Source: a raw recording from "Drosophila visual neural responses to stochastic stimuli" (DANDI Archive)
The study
The authors altered ion channel expression in single cell types of the Drosophila motion-detection circuit, to ask how the timing of the inputs to the direction-selective T4 and T5 cells sets the speed tuning of motion detection. T4 (light edges) receives excitation from Mi1 and Tm3 and inhibition from Mi4 and the amacrine cell CT1.

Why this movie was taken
It is one of many recordings collected to measure visual responses of individual cell types with and without manipulation. This is a female control fly (Mi4_GC6f, no manipulation listed), alive, with Mi4 neurons in the optic lobe expressing GCaMP6f (brighter when calcium rises). Two-photon imaging, 930 nm excitation; one grey fluorescence panel. The session used visual stimuli, but what was shown during this clip, and when, is not stored. The clip is an excerpt (raw frames 2173-2952 of 11577), 4 raw frames averaged per movie frame: 195 frames, about 0.31 s apart, 0-59.69 s, assuming the stated 13 Hz (the series header says 3 Hz, taken as an error). Frames appear already motion-corrected, which can leave black margins and jumps; 1 px smoothing, fixed contrast, no bleaching correction. Stripes or uniform flicker are probably stray stimulus light. Scale not recorded; orientation may be rotated or mirrored. The clip was not chosen for its content and may be uneventful.

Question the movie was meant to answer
Does calcium fluorescence in Mi4 neurons change over time during a visual stimulation session in a control fly, and if so where and with what time course?

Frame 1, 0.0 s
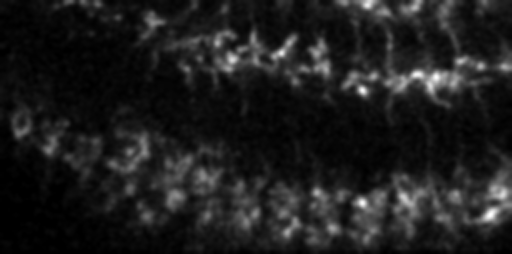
Mi4 neurons are columnar interneurons of the medulla, roughly one per point in visual space. Each sends a thin neurite across the layers, with arbors at particular depths. Other work shows that they release GABA and depolarise to light increments in a slow, sustained way. In the innermost medulla layer, M10, they inhibit T4 dendrites on the side opposite Mi9, with fast Mi1 and Tm3 excitation in between. That delayed inhibition helps T4 tell direction and influences its speed tuning. This control recording probes how Mi4 calcium normally behaves during visual stimulation, reported by GCaMP6f brightness.

Here the Mi4 arbors form stacked layers. A broad band is divided into repeating clumps, probably the neighbouring columns' terminals in the inner medulla (M8-M10), where T4 would be contacted. Across a dim gap lies a thinner layer of branching neurites, and part of another arbor layer lies beyond it; slender processes run between the layers, as expected for cells crossing the neuropil. The layer assignment is inferred from shape, since orientation is not recorded.

The arbors already fluoresce, but unevenly. One frame cannot separate calcium from differences in indicator level, membrane density or focal plane, so this is only a baseline, and the stimulus at this moment is unknown.

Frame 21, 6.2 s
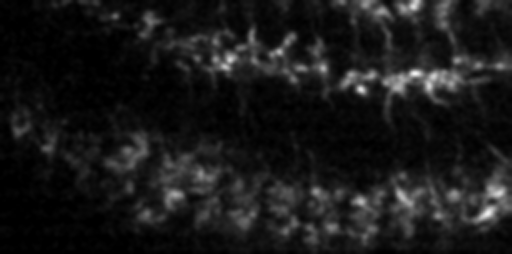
Mi4 calcium probably falls across many columns partway through these six seconds. The presumed inner-medulla terminals hold their level until about 3.4 s, lose roughly 15% between 3.7 and 4.6 s, then stay low. The middle arbor layer takes part: its compact varicosity and most of its brightest stretch dim too, more gradually, to 6.2 s.

Mi4 depolarises with light, so a drop in luminance, or the end of an earlier response, would lower calcium in many columns at once. GCaMP6f decays within about a second, so a fall this quick is compatible with calcium clearing. Bleaching would not produce a step followed by a plateau.

A small focal shift is probably superimposed. The oblique neurite at the edge of the middle layer fades, the ring-shaped terminal at the tapered end of the band loses its outline, and different segments of the thin processes crossing the gap come into view. These changes concern single cells, whereas the terminals dim together and keep their pattern. With one step and no stimulus record, a visual cause is only a guess.

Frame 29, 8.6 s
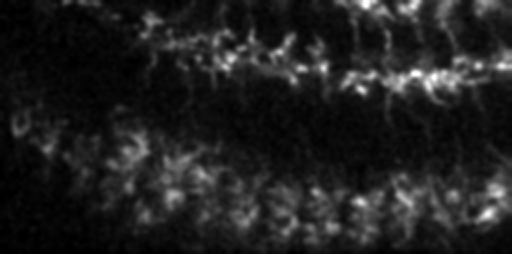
Mi4 calcium probably rises abruptly across the columns at the end of this interval. The presumed inner-medulla terminals stay at their low level until 8.3 s, then every column in the band brightens within one frame, by about a quarter on average at 8.6 s. Parts of the middle arbor layer rise with them. A luminance increment would depolarise Mi4 in many columns at once, and a single frame is within GCaMP6f's rise time. How long the gain lasts is not yet known.

The terminals keep their outlines as they brighten, which fits calcium better than a new optical section. Focus does vary in other cells: the oblique neurite near the inner terminals fades after 6.2 s, and different lengths of neighbouring neurites come and go. The outermost visible arbors brighten earlier, from about 7.1 s, while the neurites joining them to the middle layer sharpen, so that change is probably separate.

The ring-shaped terminal regains its outline by 8.3 s, which favours back-and-forth focal movement over steady drift, but it does so before the shared rise.

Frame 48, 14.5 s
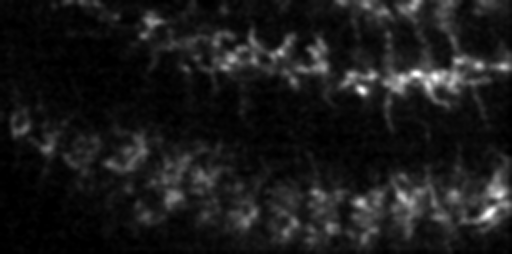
Mi4 sustains the shared rise for about five seconds. The presumed inner-medulla terminals stay high from 8.6 to 13.5 s, then fall together by about 20% between 13.8 and 14.5 s, in every column of the band. A maintained plateau that ends within a second suits the slow, sustained light response described for Mi4 in other work, followed by calcium clearing when luminance drops. The earlier fall near 3.7 s came ten seconds before this one, so the changes may follow a repeating stimulus, which remains to be seen.

The middle arbor layer follows more weakly: its brightest stretch and the arbor above the descending neurite are higher during the plateau and slip afterwards. One upward branch peaks near 12.6 s and has faded by 14.5 s, perhaps with extra local calcium in one or a few cells.

The outermost arbors do not share the plateau. They dim from about 10.5 s and reach a low near 14.2 s. Near the tapered end, diffuse clumps thin into ring- and crescent-shaped outlines as processes leaving the middle layer sharpen, so some focal movement probably adds to the calcium signal.

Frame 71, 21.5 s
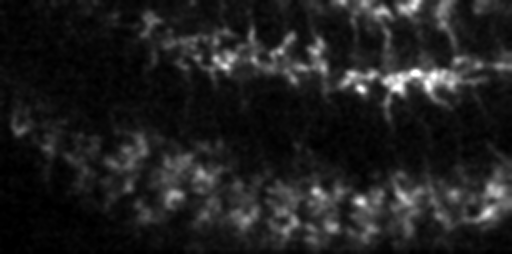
Mi4 begins a second shared calcium rise, ten seconds after the first. The presumed inner-medulla terminals stay low from 14.5 s, reach their minimum near 17.5 s, and climb across the columns between 18.5 and 19.1 s. They sag around 20.6 s and are high again by 21.5 s. Rises at 8.6 and 18.5 s and falls near 3.7 and 13.8 s fit alternating five-second high and low states, as expected if luminance were switched at a regular interval, with light driving the high state. The recovery also rules out bleaching as the main cause of the dimming.

One middle-layer arbor brightens later. Between 20.3 and 21.5 s its branches and the start of the neurite it sends toward the inner medulla brighten together, while the compact varicosity beside it barely changes. A depolarised cell could show calcium through connected parts, although the neurite's far end is not visible and the ring-shaped terminal opens into a cup at the same time, so focus may contribute.

An outermost arbor brightens near 16.9-17.8 s, while the inner terminals are low. That layer therefore does not simply copy the terminal signal.

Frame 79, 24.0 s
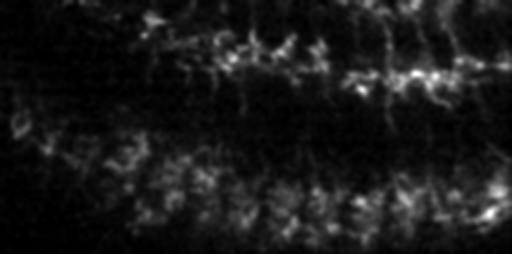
Mi4 ends its second high state here. The presumed inner-medulla terminals stay bright from 21.5 to 23.4 s, then lose about 20% by 24.0 s, in every column of the band. This comes five seconds after the rise at 18.5 s and ten after the fall at 13.8 s, so the regular alternation continues. A luminance decrement that lets Mi4 repolarise would explain it, and one second is enough for GCaMP6f to decay.

The flagged middle-layer arbor and its neurite follow a different course. The arbor loses part of its extra signal by 21.8 s, while the neurite keeps brightening to a peak near 22.8 s. Both have faded by 24.0 s, when the terminals also fall, so this candidate may be part of the shared response with local differences in timing rather than an isolated event. The compact varicosity and the curved neurite change less.

Focus contributes at the edges: the ring-shaped terminal closes again by about 22.5 s, and another descending neurite appears further along the middle layer. The ring does not dim with the main band.

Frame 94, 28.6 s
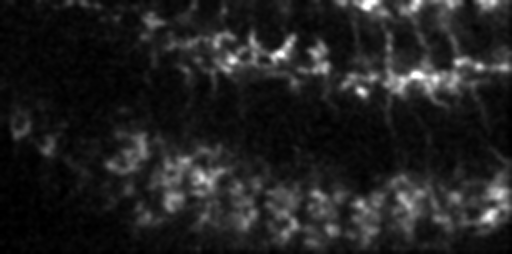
Mi4 starts a third shared rise on schedule. The presumed inner-medulla terminals stay low from 24.0 to 28.0 s, begin to brighten at 28.3 s and are about a quarter to a third brighter at 28.6 s, all along the band. The previous rises were at 8.6 and 18.5 s, so Mi4 repeats a ten-second cycle, most simply explained by regularly alternating luminance. The timing predicts a high state of about five seconds.

The V-shaped branch in the middle layer brightens slightly earlier, from about 28.0 s, so it may carry a local calcium rise or a change in section in addition to the shared step.

Some cells do move through focus at this moment. The ring-shaped terminal and the faint arbor beside it dim slightly, a descending neurite visible in the gap until 27.7 s nearly disappears, and another thin neurite becomes easier to follow. Such changes differ from cell to cell, while the terminals brighten together and keep their outlines, so focus alone does not explain the step. The outermost arbors also brighten, but they were varying from 25.5 s.

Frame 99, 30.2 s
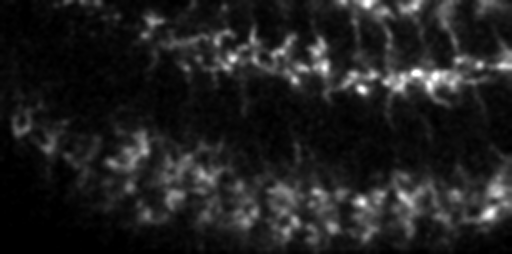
Mi4 terminals hold their raised calcium signal while one middle-layer branch loses its own. The presumed inner-medulla terminals remain 10-18% above their average from 28.6 to 30.2 s, with some mid-band columns still brightening, so the shared rise is maintained as in the earlier cycles. That fits a sustained response to light.

The V-shaped branch in the middle layer fades over about 1.5 s. Because its signal rose before the terminals and falls while they stay high, it probably reflects a local calcium event or a small change in section, not the end of the shared response.

Focus still varies. The ring-shaped terminal and the small arbor beside it recover, and a faint arbor emerges in the space before the next terminal. A short neurite segment just above the inner terminals builds up from about 29 s, while a descending neurite further along the middle layer is visible over a shorter length. These cells trade visibility one by one, without lowering the terminal band as a whole.

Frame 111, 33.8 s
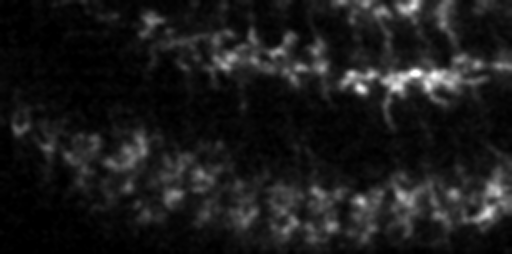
Mi4 ends its third high state here. The presumed inner-medulla terminals stay bright until about 33.2 s, then fall by roughly 15-20% by 33.8 s in every column of the band. The high state therefore lasted about five seconds again, and the fall comes ten seconds after the one near 23.7 s. A periodic drop in luminance, with Mi4 repolarising and calcium clearing, is the simplest explanation.

Middle-layer arbors toward the tapered end dim at the same time, but the brightest stretch holds and its descending neurite stays distinct, so the middle layer does not follow the cycle uniformly. The faint arbor beside the ring-shaped terminal becomes clearer, and one process linking the middle and outer layers nearly vanishes. Those opposite changes suggest a small focal shift on top of the calcium fall.

The V-shaped branch brightens briefly near 32.6 s and then fades with the terminals, a weak candidate for local calcium activity. The short neurite above the inner terminals weakens after about 31 s and again by 33.8 s.

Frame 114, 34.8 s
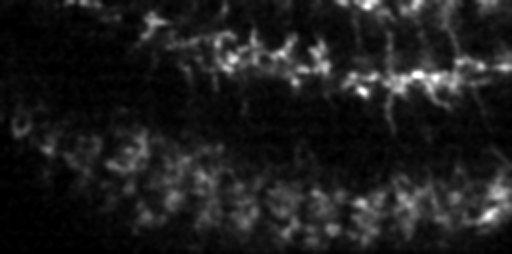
Mi4 terminals remain in their low state while the middle-layer arbors recover. The presumed inner-medulla terminals regain only a little between 33.8 and 34.8 s and stay well below the preceding plateau, so their calcium probably remains low, as in earlier low phases of the cycle. The recovery elsewhere is not a new shared response.

The middle-layer arbors toward the tapered end look dim and smeared at 34.2 s, then several neighbouring ones, including the V-shaped branch, brighten together by 34.5 s and hold to 34.8 s. They also sharpen, and thin processes linking the middle and outer layers reappear in step, while the brightest stretch of the layer does not gain. A faint looped neurite emerges above the inner band. Brief tissue movement and a return of the optical section explain most of this, although a calcium rise in a few columns could be this fast with GCaMP6f. The different behaviour of the two layers shows that focus and the slower terminal cycle can be told apart here.

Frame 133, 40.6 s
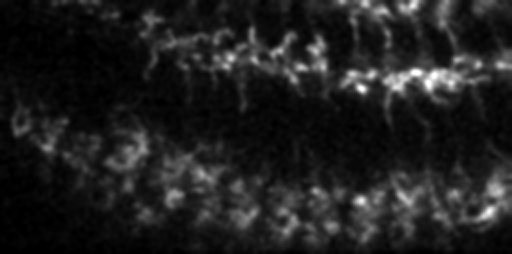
Mi4 begins a fourth shared rise, again ten seconds after the last. The presumed inner-medulla terminals stay low until about 37.8 s, climb from 38.2 s, and reach about 30% above that low level by 39.1 s, in every column of the band. They remain high to 40.6 s. The V-shaped branch and other middle-layer arbors fade to a low near 37.5 s and recover by 38.8-39.7 s, so parts of both layers rise in the same second. Alternating luminance driving Mi4 calcium fits this timing.

The bead below the V-shaped branch also shows a larger, separate event: it nearly doubles between 34.2 and 35.4 s, falls back by 37.2 s, and rises again with the shared step. The first peak occurs while the terminals are low, so it may be local calcium in one cell, or that bead passing through best focus.

A neurite that was a faint, detached segment becomes a longer, almost continuous process by 39.7 s. By 40.6 s another arbor reveals a descending branch and several inner terminals resolve into sharper rings. Focus therefore adds fine changes to the shared rise.

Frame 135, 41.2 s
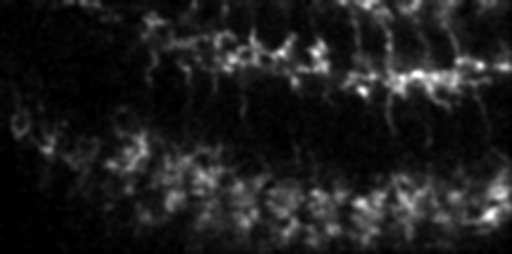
Mi4 terminals stay in their raised state through this short interval. The presumed inner-medulla terminals hold the level reached near 39 s without a further step, so the shared calcium signal is being maintained.

The visible changes concern which parts of cells are in focus, most clearly in the last third of a second. Beneath the brightest stretch of the middle layer, one descending neurite loses its oblique upper part while its lower segment stays visible, and another nearer the tapered end breaks up near its arbor as thin processes beside it become clearer. Calcium clearing from a connected process would not readily leave such detached pieces, so a shift of the optical section is the better explanation. A mid-band ring also fills into a diffuse clump, while the ring-shaped terminal and its neighbour at the tapered end dim.

The V-shaped branch and the arbor beside it brighten modestly by 41.2 s, perhaps with some local calcium rise, but only the last frame shows this clearly.

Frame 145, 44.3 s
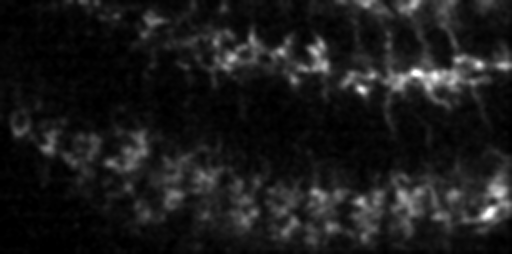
Mi4 ends its fourth high state late in this interval. The presumed inner-medulla terminals stay bright until about 43.4 s, then fall by about 20% by 44.3 s, in every column of the band and mostly within the first third of a second. The high state again lasted about five seconds, and this fall follows the previous one by ten. Mi4 repolarising after a regular luminance drop would explain a loss this broad and this well timed.

The middle layer takes part. The V-shaped branch stays raised, with fluctuations, until 43.4 s and fades in the same step, as do neurites leaving the layer toward the tapered end. Its coincidence with the terminals suggests that it follows the shared response. One spot in the brightest stretch is also stronger from 41.8 to 43.4 s, then weaker.

Some cells depart from the pattern through focus or local activity. The faint terminal two columns in from the ring-shaped one gains a clear outline from about 42.8 s and fades only slowly after the step, and a detached neurite segment in the gap fades, returns and weakens again.

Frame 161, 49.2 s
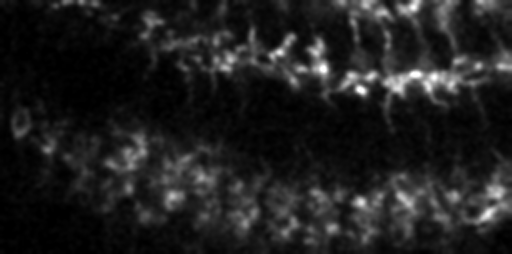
Mi4 starts a fifth shared rise, ten seconds after the fourth. The presumed inner-medulla terminals remain low from 44.3 to 48.3 s, brighten from 48.6 s, and by 48.9-49.2 s stand about 30% above the low level in every column of the band. Many middle-layer arbors rise with them, including the V-shaped branch and the compact varicosity. Joint brightening of terminals and arbors, at the time expected from earlier cycles, favours light-driven depolarisation of the Mi4 population, with calcium entering both layers.

Focal changes accompany the step. The terminals next to the ring-shaped one turn faint and diffuse, one process linking the middle and outer layers strengthens gradually from about 46.8 s, before the step, and the detached neurite segment in the gap fades. The descending neurite is clear at 46.8 s, weak at 47.7-48.3 s and clear again at 49.2 s. Its return coincides with the shared rise, so calcium may contribute there, although its earlier weakening fits focus or the low phase equally well.

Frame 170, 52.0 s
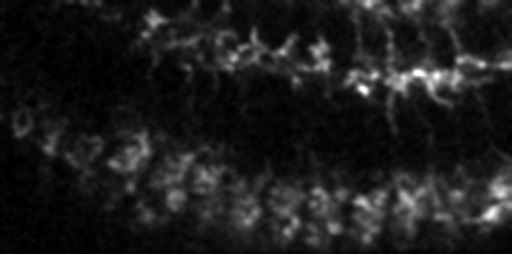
Mi4 terminals sustain the rise that began at 48.6 s. The presumed inner-medulla terminals stay high through 52.0 s, with a broad maximum near 51 s, as in earlier high phases. A maintained signal across columns is what a sustained light response in Mi4 should produce.

The middle layer is less uniform. The bead below the V-shaped branch loses its extra signal by 49.8 s and stays lower, and its thin descending branch is nearly gone by 52.0 s. The compact varicosity stays bright, and the main descending neurite remains raised, even though the bead has faded. Local differences in calcium could do this, but the bead also blurs as it dims, so it has probably left best focus.

Other cells come into focus over the same period: the terminal two columns in from the ring-shaped one recovers its ring outline by about 51.7 s, and a middle-layer arbor resolves into a loop from 50.2 s. Focus therefore changes the appearance of individual cells while the terminal band as a whole stays high.

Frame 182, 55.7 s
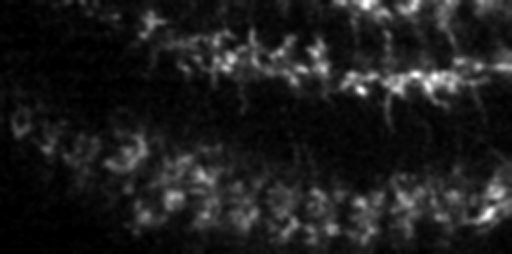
Mi4 ends its fifth high state in this interval. The presumed inner-medulla terminals stay bright until 53.5 s, then lose about a fifth to a quarter of their signal by 54.5-55.1 s, in every column of the band. The fall comes ten seconds after the one near 43.7 s and closes another high state of about five seconds, as expected if luminance alternates regularly. The main descending neurite of the middle layer peaks at 53.5 s and then fades too.

A smaller, brief rebound follows near 55.7 s, strongest in terminals toward the tapered side and in middle-layer arbors such as the bead below the V-shaped branch. It is weak or absent in columns nearer the far end and falls outside the cycle, so local activity or movement is more likely than a shared light response. The processes linking the middle and outer layers weaken at the same moment.

The terminal two columns in from the ring-shaped one brightens and gains an outline from 53.8 s, just as the band falls, while the ring opens into a cup and later closes. Those opposite changes probably come from focus.

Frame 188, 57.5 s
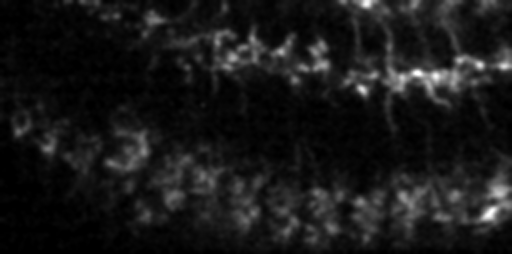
Mi4 returns to the low state of its cycle. After the brief rebound at 55.7 s, the presumed inner-medulla terminals in the middle of the band and toward its tapered side decline over about 1.5 s and are low by about 57 s. Low calcium at this phase matches the earlier cycles, while the ring-shaped terminal and the bright far-end terminal largely hold, as they did before.

The middle-layer gain at 55.7 s does not last either. The bead below the V-shaped branch is still raised at 56.0 s and then fades through 57.5 s, together with several neighbouring arbors. Calcium clearing could take this long, but the processes linking the middle and outer layers come back into view as long, nearly continuous neurites at the same time, which suggests that the optical section also returned to its earlier depth.

The main descending neurite weakens by 56.3 s and stays weak to 57.5 s. A low signal in terminals, arbors and neurite together fits a resting phase of the shared response better than focus alone.

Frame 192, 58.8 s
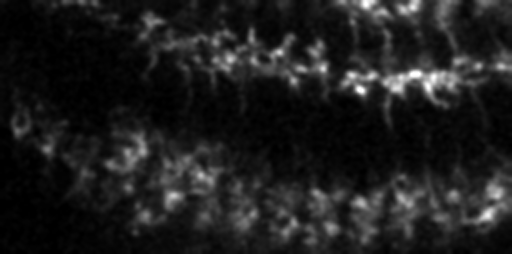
Mi4 starts a sixth shared rise, on the same ten-second schedule. The presumed inner-medulla terminals stay low until 58.2 s, brighten at 58.5 s and hold the gain at 58.8 s, in every column of the band and by about a quarter. Many middle-layer arbors brighten by 58.8 s too, including the compact varicosity and the curved neurite with its arbor. A luminance step that depolarises Mi4 would raise calcium in both layers, and the rise is within GCaMP6f's speed.

A brief blur at 58.2 s comes just before the rise. It softens the ring-shaped terminal and its neighbours and then reverses, so part of the sharpening at 58.5 s is movement. That does not account for a gain across the whole band, above the level seen before the blur.

By 58.8 s several descending neurites emerge toward the tapered end, one process joining the middle and outer layers fades just above the bright stretch, and a small loop above the inner band sharpens. These cell-by-cell changes probably come from focus, added to the shared rise.

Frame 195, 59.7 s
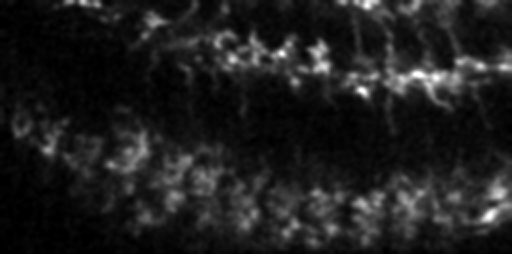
Mi4 terminals keep the raised signal that began at 58.5 s. The presumed inner-medulla terminals stay high to 59.7 s, where the clip ends, so this sixth high state is cut short.

Middle-layer arbors vary on top of it. The arbor above the main descending neurite and several toward the tapered end lose part of their 58.8 s gain by 59.1 s, while the V-shaped branch brightens by 59.4 s and holds, and the compact varicosity stays bright. The neighbour of the ring-shaped terminal gains strongly at 59.4 s. Local calcium could do some of this, but a process linking the middle and outer layers sharpens as well, so focus contributes.

Over the minute, Mi4 calcium most probably alternates between high and low states of about five seconds each. The terminals rise near 8.6, 18.5, 28.5, 38.5, 48.6 and 58.5 s and fall near 3.6, 13.6, 23.6, 33.6, 43.6 and 53.6 s, across the whole band, with weaker changes in the middle layer. A rhythm this regular implies a periodic stimulus, probably alternating luminance, although the stimulus itself is not recorded here.

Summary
Mi4 neurons are columnar medulla cells that supply GABAergic inhibition to the base of T4 dendrites in M10 (PMC5435463), and their voltage follows luminance (PMC8891015). Here their arbors form stacked layers joined by thin neurites, with clumped columnar terminals presumed to lie in the inner medulla.

Mi4 fluorescence alternated between high and low states of about five seconds. The inner terminals rose near 8.6, 18.5, 28.5, 38.5, 48.6 and 58.5 s and fell near 3.6, 13.6, 23.6, 33.6, 43.6 and 53.6 s. Each step involved the whole band and took about a second or less; the high state was about 20% brighter on average. The middle layer followed more weakly and unevenly; the outermost arbors did not follow. Small focal shifts made single neurites and outlines come and go, and some cells had local changes of their own, but there was no net fade.

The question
Yes. Mi4 fluorescence changes with a ten-second period, mainly in the presumed inner-medulla terminals, as a rapid rise, a plateau of about five seconds and a fall within about a second. Calcium is the likely cause: all columns of the band step together while keeping their outlines, the timing is regular, and sideways movement and sharpness hardly follow it. Stray stimulus light would add to everything alike, yet the bright far-end terminal barely changes. The plateau fits a sustained response to light, so the high states were probably bright periods. Stimulus times were not stored, so this is inferred from the rhythm; a rhythm near ten seconds also appears in two of four other control flies examined. The 8.3-8.6 s and 43.4-44.3 s frames show a rise and a fall.

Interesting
1. The response was largest in the middle of the inner band (about 25-28%), only about 5% at its far end, and about 8-13% in the brightest middle-layer stretch. The stimulus may have covered only part of the visual field of these columns, and Mi4 terminals may respond more strongly than other arbors. Confidence is moderate for the pattern and low for the cause, since out-of-focus light, and ceiling brightness at a few spots, could lower the measured change. Mapping receptive fields while recording both layers with a calcium-insensitive marker would test it.

2. Parts of the middle layer kept a different time course. The main descending neurite was still brightening late in several high states (peaks near 13.5, 22.8, 42 and 53.5 s), while the terminals stepped up quickly. The bead below the V-shaped branch nearly doubled at 35.4 s, in a low state. Calcium may build up slowly in the neurite, and single cells may have their own events. Confidence is low, because thin neurites are sensitive to focus. Fast volumetric imaging of single Mi4 cells during timed flashes would separate these.

3. Several terminals appear as rings or cups around a dim centre. Mi4 processes may wrap around other neurites in the column core. I am fairly sure of the shape, which recurs, but not of the arrangement. Labelling single Mi4 cells together with Mi1, Tm3 or T4, or checking the connectome, would show what fills the centre.

